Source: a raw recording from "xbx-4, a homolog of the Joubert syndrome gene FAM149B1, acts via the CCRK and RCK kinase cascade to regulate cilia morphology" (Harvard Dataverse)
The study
The authors film GFP-tagged XBX-4, the worm homolog of the Joubert syndrome protein FAM149B1, in sensory cilia of live C. elegans, wild type or mutant for dyf-18 (DYF-18 is the worm CCRK kinase). The deposit holds movies of AWA, amphid and phasmid cilia, with kymographs and particle velocities. All recordings are included, also those filed as not moving or discarded, so movement should not be assumed.

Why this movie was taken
It is one of several dyf-18 mutant recordings of AWA, an olfactory neuron in the head. Grey is XBX-4::GFP (488 nm), expressed from a gpa-4-derived AWA promoter (promoter and tag order inferred from the file name); dendrites and autofluorescence may also appear. Single plane, 253 frames, 0.301 s apart, 0 to 75.8 s; full field 512 x 512 px, 0.133 µm per pixel (about 68 µm across). No stimulus is recorded; age, immobilisation and body orientation are unknown. Contrast is fixed with gamma 0.5, so bright spots may clip; light smoothing, no bleach correction. The stack was probably motion-aligned: shifting black edges and whole-image jumps or rotations can be artefacts.

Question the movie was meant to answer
Where is XBX-4::GFP in and around the AWA cilia of a dyf-18 mutant, and does any of it move along them during the recording?

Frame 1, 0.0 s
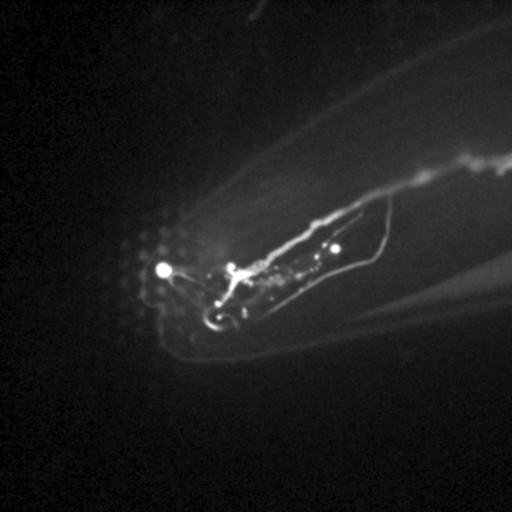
The AWA olfactory neuron sends a dendrite to the nose, where its ciliary base gives rise to cilia that normally branch into a fan of fine, odour-sensing endings. Cilia have no ribosomes, so in these and other cilia, intraflagellar transport (IFT) carries building material along axonemal microtubules: kinesin-2 outward, dynein back. In earlier work, DYF-18/CCRK activated the kinase DYF-5; together they limited cilium length, partly through IFT and microtubule stability, and shaped AWA branching (PMC9391949). The movie asks whether XBX-4 still enters these mutant cilia and rides along them.

At the start, XBX-4::GFP fills the dendrite, which runs forward to an intensely labelled expansion, probably the ciliary base. From there a short, thick process ends in a bulb beside a curled filament, while small puncta lie scattered just behind. The ending has a few long, separate processes and no fan like the one XBX-4::GFP outlines in wild-type recordings of the same set. A long, thin process hooks back and meets the dendrite in projection; it may be an overgrown or misdirected cilium, but contact in one plane does not prove a join. A saturated blob near the nose tip, joined to faint filaments, could be protein accumulated at a ciliary end; the regular dots around it are probably optical. XBX-4 thus reaches apparent ciliary processes, but unevenly, and one frame cannot reveal transport.

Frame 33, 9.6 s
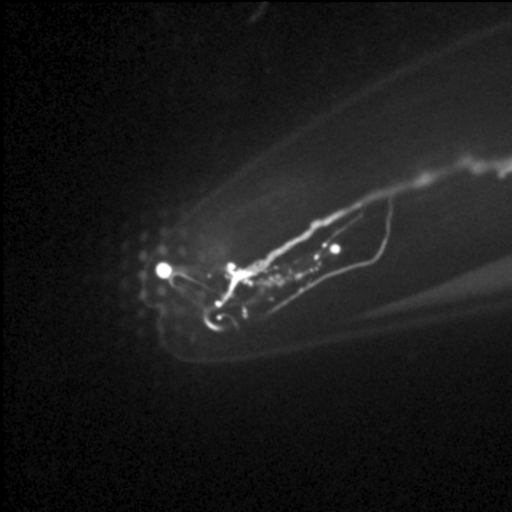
Most XBX-4::GFP that can be resolved stays where it was, so the mutant AWA ending looks like a set of stable or slowly exchanging pools over these ten seconds. The ciliary base and the blob near the nose remain saturated, and the curled filament and the long hooked process keep their shape and relative brightness, with no bright packet passing along them.

In other C. elegans cilia, IFT trains move at roughly 0.5 to 1.2 µm/s and would cover about 5 to 12 µm in this time. AWA is a harder case: in wild type, the IFT protein OSM-6 was seen moving only in the main ciliary stalk and very rarely in the thin branches (PMC11593760), so quiet thin processes need not be a defect. The puncta behind the base keep their places relative to one another, so they are not behaving as trains. They may be protein stalled in misshapen branches, or vesicles shed from the cilium and perhaps taken up by glia; their position alone cannot decide. Faint or sparse trains could still be hidden within the smooth signal of the long process, and saturation would mask exchange at the base, so transport is not ruled out.

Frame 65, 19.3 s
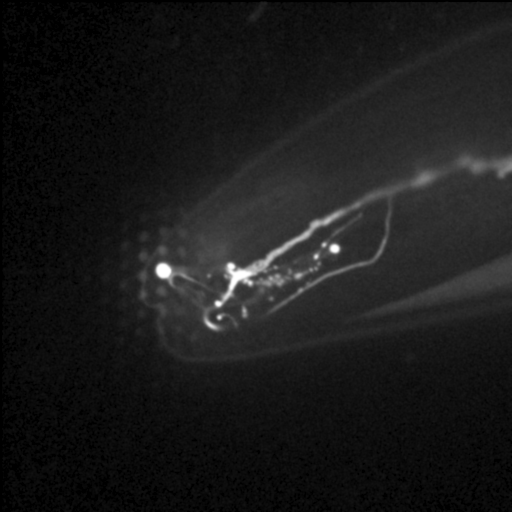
XBX-4::GFP remains in the same pools for a second ten-second stretch, which strengthens the reading that most of it is held in place or exchanges without visible net change. The puncta behind the ciliary base keep their pattern. The long hooked process is about 25 µm long, so a train at usual IFT speeds would need some 20 to 50 s to cross it and should appear at successive positions, yet no distinct packet advances along it. Weak or closely spaced trains could still be lost in its smooth signal.

The one slight difference is near the nose, where a faint filament from the saturated blob can now be followed further back, almost to the short process leaving the base. This modestly supports the blob being the swollen end of an AWA ciliary branch. The filament more likely came into focus than grew or filled with XBX-4, since the small puncta beside the curled filament also blur together slightly.

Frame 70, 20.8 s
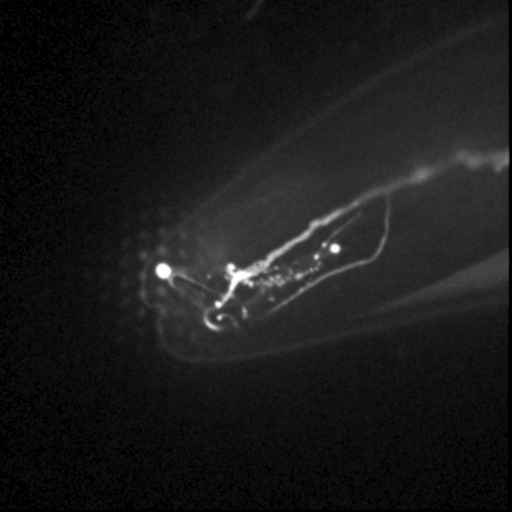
The worm's head swings slightly as a unit here, while XBX-4::GFP stays in its existing pools. The dendrite behind the hooked process shifts by about 0.5 to 0.7 µm between roughly 19.6 and 20.5 s and then holds, whereas the ciliary base, curled filament and nose blob keep their places. Material outside the worm shifts by a similar 0.6 µm, and the displacements largely fit a rotation of about one degree around the ciliary region. A small movement of the whole head, re-centred by frame alignment, therefore explains most of the change; local bending or a muscle twitch is not needed, though a little may be added. The neuron is carried passively and neither grows nor moves protein.

A train at usual IFT speeds would cover about 0.5 to 1.8 µm in this interval, enough to resolve if bright, yet the puncta beside the large isolated spot keep their spacing and no packet advances along the hooked process. This again favours held or slowly exchanging XBX-4, with faint trains still possible. The top of the hooked process shifts with the dendrite, but tissue around both moves together, so this does not show that they are joined.

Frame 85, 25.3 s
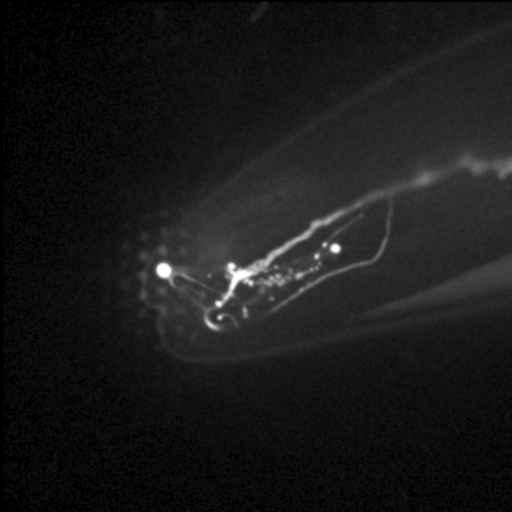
The worm's head swings back to where it was before about 20 s, and XBX-4::GFP is carried along rather than transported. Between about 21.7 and 22.6 s the proximal dendrite and the diffuse tissue behind the hooked process return by up to about 0.8 µm, reversing the earlier shift, and then hold to within about 0.1 to 0.2 µm of their positions at 19.3 s. Material outside the worm returns too, and most of the displacement fits a rotation of the whole scene, growing with distance from the nose. A brief, reversible movement of the head seen through alignment is thus more likely than lasting bending or slip; a small elastic flex of the tissue cannot be excluded. The ciliary base and nose blob keep their places relative to each other.

A train at usual IFT speeds would cover about 2 to 5 µm here, yet the puncta keep their pattern, and a small bright bead along the lower hooked process, present since the start, stays put. That bead may be XBX-4 held at a local swelling. The top of the hook still meets the dendrite after the swing, which is compatible with a connection but does not prove one.

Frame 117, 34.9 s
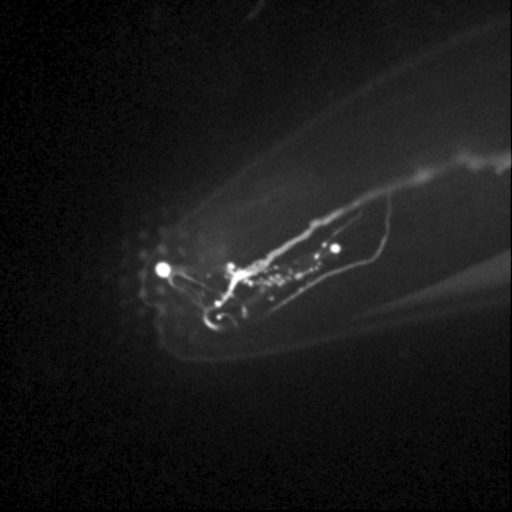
The mutant neuron keeps XBX-4::GFP in the same pools, and a slow drift of focus brings more of the ciliary outline into view. Faint filaments from the lower side of the nose blob can now be followed back to the junction between the bulb and the curled filament, and the upper one almost to the short process. Over the same period the two spots beside the curled filament merge toward a streak and the rear of the hooked process softens. These changes have built up steadily since the start without reversing, at places lying at different depths, so the focal plane is moving through fixed processes; ciliary growth or filling would not blur the hook. The blob is thus probably in continuity with the ciliary processes at more than one point.

After about 33 s the head swings again, carrying the proximal dendrite about 0.5 µm. Material outside the worm shifts as far, so this is mainly movement of the whole head seen through alignment.

The bead on the lower hooked process has kept its place for all 35 s, so it is probably a local swelling or stalled protein. The hindmost puncta keep their row, in line with a thin filament, hinting that some lie within a process rather than in shed vesicles. Faint trains remain possible.

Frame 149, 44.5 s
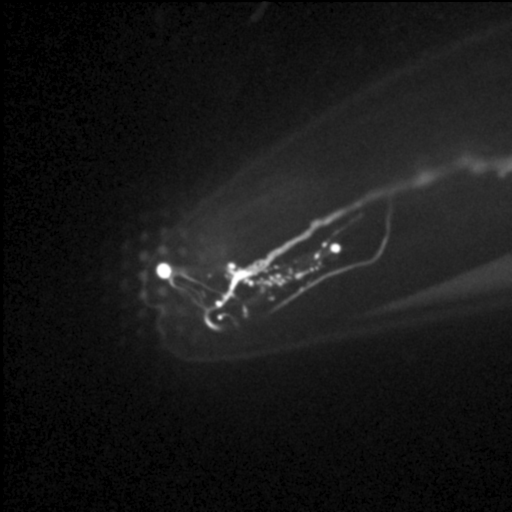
The nose tip flexes briefly, while XBX-4::GFP again shows no resolvable transport. The blob near the nose shifts about 0.6 to 0.7 µm within a second from 39.4 s, holds until about 41.5 s and is nearly back by 43 s. The ciliary base barely moves and the puncta behind it shift about 0.2 µm the other way, so the tissue really deforms here, unlike the earlier swings in which material outside the worm turned as well. A small muscle contraction and relaxation is likely; the reversal rules out ciliary growth, and the blob moves as a whole rather than shedding IFT particles.

From this flex onward a faint arc can be traced from the short process toward the streak beside the curled filament, and it stays faintly visible afterwards. The upper filament from the blob now reaches the short process, and the lower ones reach the junction of bulb and curled filament more clearly. The flex and the slow focus drift together probably brought processes already lined with XBX-4 into the plane. This strengthens the case for ciliary branches ending in, or passing through, the blob, although filaments could cross in projection.

The proximal dendrite and outside material also move back by about 0.5 µm before 37 s, undoing the earlier swing. The bead on the hook has kept its place since the start, and the puncta keep their pattern, favouring stalled or held XBX-4 there, with faint trains still possible.

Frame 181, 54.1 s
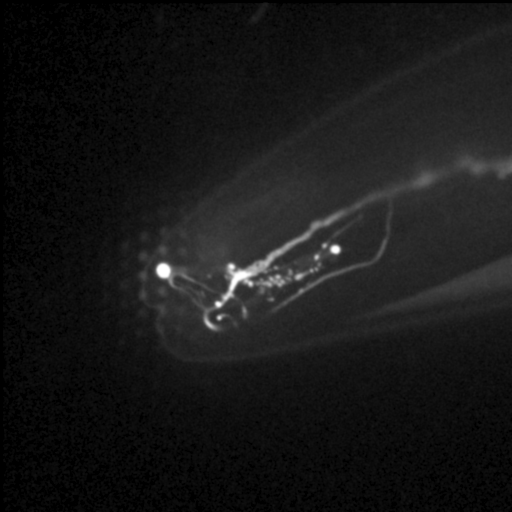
The mutant AWA ending keeps XBX-4::GFP in the same pools, while the arc from the short process leaving the ciliary base to the streak beside the curled filament becomes steadily easier to follow. XBX-4 probably already lined this arc, which has been faintly visible since the nose flexed near 40 s: it strengthens along its length without a bright front advancing, in step with the sharper puncta behind the base. The rear of the hooked process and the thin filament trailing the puncta soften at the same rate, so the focal plane is still drifting. The two spots that merged into this streak were probably parts of a looping ciliary branch crossing the focal plane rather than separate particles. Slow filling of the arc is unlikely, since it would not blur the hook.

The dendrite and nose blob barely move, so the head is quieter than before. The bead on the lower hooked process has kept its place for all 54 s, and the puncta behind the base keep their pattern. Both still favour held XBX-4, with faint trains possible.

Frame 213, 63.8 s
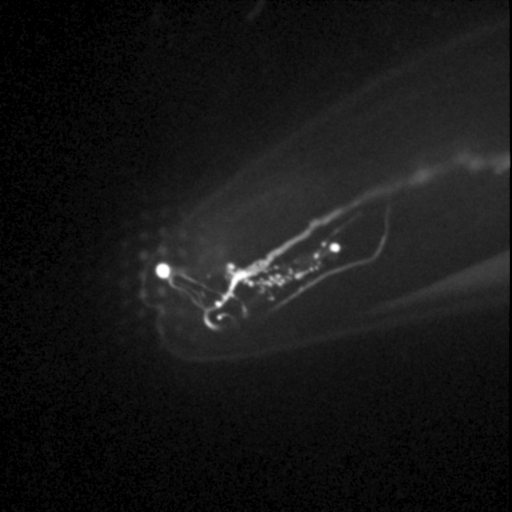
The nose flexes a second time, in the opposite sense to the flex near 41 s, and XBX-4::GFP is again only carried along. From about 56.5 to 58.5 s the blob near the nose moves about 0.4 µm away from its resting place while the puncta and round body behind the ciliary base move about 0.4 µm the other way, with the base between them nearly still. They then recover over a few seconds. Such opposed, reversible movement suggests muscle activity in the head tissue rather than ciliary growth or IFT.

The proximal dendrite, diffuse tissue and material outside the worm end about 0.4 to 0.6 µm from where they began. This pattern fits a small rotation of the whole scene, so most of that lasting offset is movement of the head seen through alignment.

The arc from the short process to the curled filament stays traceable without lengthening, and the lower filaments from the blob reach the bulb and curled filament still more clearly. That fits pre-existing looped branches lying in focus. The hook's top grows fainter where it meets the dendrite, as the same focus drift predicts. The bead on the hook and the row of puncta have kept their places for all 64 s, favouring stalled or anchored XBX-4; weak trains could still be hidden.

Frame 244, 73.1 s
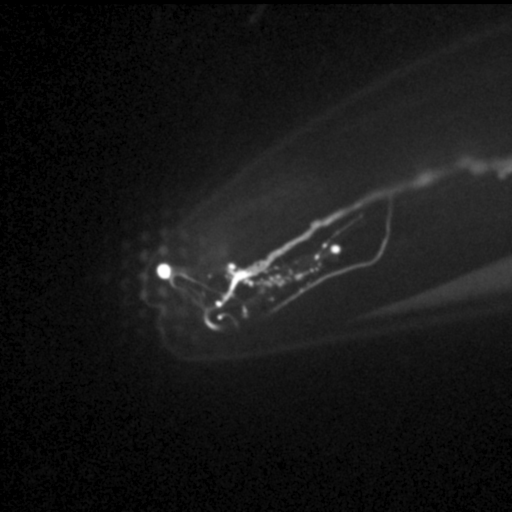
The focal plane returns abruptly to about where the recording began, and XBX-4::GFP stays in its existing pools. Until about 70 s the slow drift continues: the arc and the lower filaments from the nose blob reach their clearest, while the rear of the hooked process and the thin filament trailing the puncta are at their faintest. From about 71.5 s all of this reverses, with the hook and thin filament sharpening, the arc fading and its streak splitting back toward two spots. Changes of opposite sign with no advancing front are what fixed processes at different depths show when the plane moves. This supports the looped-branch reading and makes filling or emptying of the arc very unlikely; the worm may have shifted in depth, or the microscope may have been refocused.

The proximal dendrite also ends about 0.3 to 0.4 µm displaced, but outside material moves as far, so this is mostly movement of the whole head.

The hook's top again clearly meets the dendrite, about 23 µm behind the base, as at the start. If joined there, it could be a dendritic side branch rather than a cilium, and its lack of IFT trains would then say little about ciliary transport. An overgrown cilium whose tip touches the dendrite in projection remains possible. The bead on the hook has kept its place for all 73 s, and the hindmost puncta line up along the filament, favouring XBX-4 held within a process. Weak trains remain possible.

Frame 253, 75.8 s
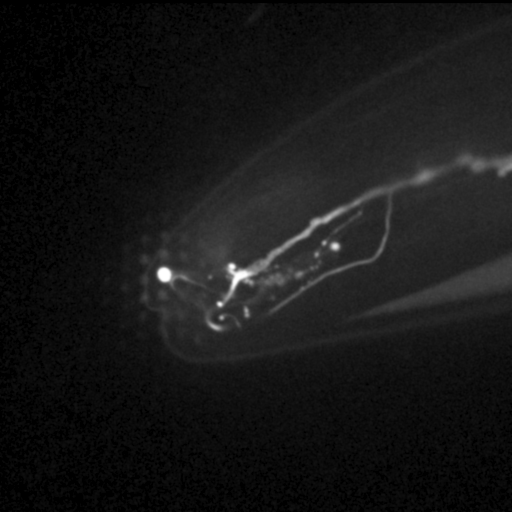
The nose flexes once more as the recording ends, with XBX-4::GFP still in its existing pools. From about 74.6 s the nose blob moves about 0.5 µm, in the same sense as at 41 s, while the puncta behind the base move about 0.3 µm the other way and the base barely moves. This is tissue deformation, probably muscle activity, rather than transport. The clustered puncta blur by about 73.4 s as the jump in focus finishes, while the two spots beside the curled filament separate and the hook and thin filament reach their sharpest. The change fits a shifted focal plane, not loss or delivery of XBX-4.

The bead on the hooked process has stayed put for the whole recording, and the hindmost puncta keep their row along the filament. Across the movie, XBX-4 reaches apparent ciliary processes, but no train stands out on the hook, the filament with the puncta or the lower filament from the blob. It may be anchored or stalled; trains fainter than a few per cent of the local signal, or exchange within saturated pools, could still be hidden. In another dyf-18 recording of the set, XBX-4::GFP does travel outward along thin ciliary processes, at roughly 0.6 µm/s, so losing DYF-18 does not by itself stop it and the stillness here may belong to this animal. The hook still meets the dendrite, leaving its identity as cilium or side branch open.

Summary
AWA is an olfactory neuron whose dendrite ends at the nose in branched cilia. Cilia cannot make protein, so motors carry material along their microtubules; DYF-18/CCRK activates DYF-5, and the two limit cilium length and shape AWA branching (PMC9391949). In this dyf-18 mutant the ending lacks the fan seen in wild-type recordings. XBX-4::GFP filled the dendrite, the probable ciliary base, a curled filament, a nose blob, a row of puncta and a long hooked process at 0 s, and occupied the same pools at 75.8 s.

The head moved more than the protein did. Near 20 s the dendrite and material outside the worm swung together by about 0.6 µm and returned by 22.6 s, mostly a movement of the whole scene. The nose itself flexed near 41 s (blob about 0.65 µm), near 57 s in the opposite sense (about 0.4 µm) and at the very end (about 0.5 µm). Focus drifted steadily until about 70 s and jumped back by 73.4 s. The drift slowly exposed an arc near the base, visible from about 40 s, and filaments linking the blob to the bulb and curled filament, and it blurred the rear of the hook; the jump undid this. A bead on the hook stayed put throughout.

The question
The movie answers this partly. XBX-4::GFP is strongest at the probable ciliary base and nose blob, and also lines the curled filament, looped arc and hooked process. It therefore probably enters the mutant cilia, although without a ciliary marker the identity of these processes is inferred.

Followed along their length over time, the hook, the filament with the puncta and the lower filament from the blob show no preferred direction of movement; repeated trains of about 10% of local brightness would have stood out. The upper filament gives only a weak, unconvincing hint of movement away from the blob, and the short process was too bright and unsteady to judge. Wild-type AWA stalks in the same set show weak outward movement, and another dyf-18 animal shows clear outward tracks at roughly 0.6 µm/s along thin processes. Stillness here therefore cannot be attributed to losing DYF-18. In wild-type AWA, OSM-6 was seen moving only in the stalk and very rarely in thin branches (PMC11593760), so absence from thin processes is weak evidence of a defect.

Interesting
First, the hooked process, about 25 µm long, meets the dendrite at one end throughout, while its other end fades about 3 µm from the looped branch. It could be an overgrown cilium that turned backward, as a thin process does in another dyf-18 animal, or a dendritic side branch. I am unsure. A z-stack with membrane, transition-zone and axonemal tubulin markers would decide.

Second, the nose blob lies about 10 µm ahead of the base, on filaments that reach the short process and the bulb with its curled filament. It could be a swollen ciliary tip where return transport fails, or protein outside the cilium. The connection is likely; the cause is a guess. Photobleaching the blob, and imaging IFT-dynein and kinesin-2 in mutant and wild type, would test it.

Third, puncta behind the base align with a thin filament, and a larger round body sits beside them. The row may be XBX-4 held within a process (moderate confidence). When IFT is lost, AWA grows extra branches from the region at the ciliary base (PMC11593760), and this filament could be one, which is a guess. The round body may be a shed vesicle (low confidence). A membrane marker with labelled glia would separate these, and rescue with dyf-18 would test dependence.

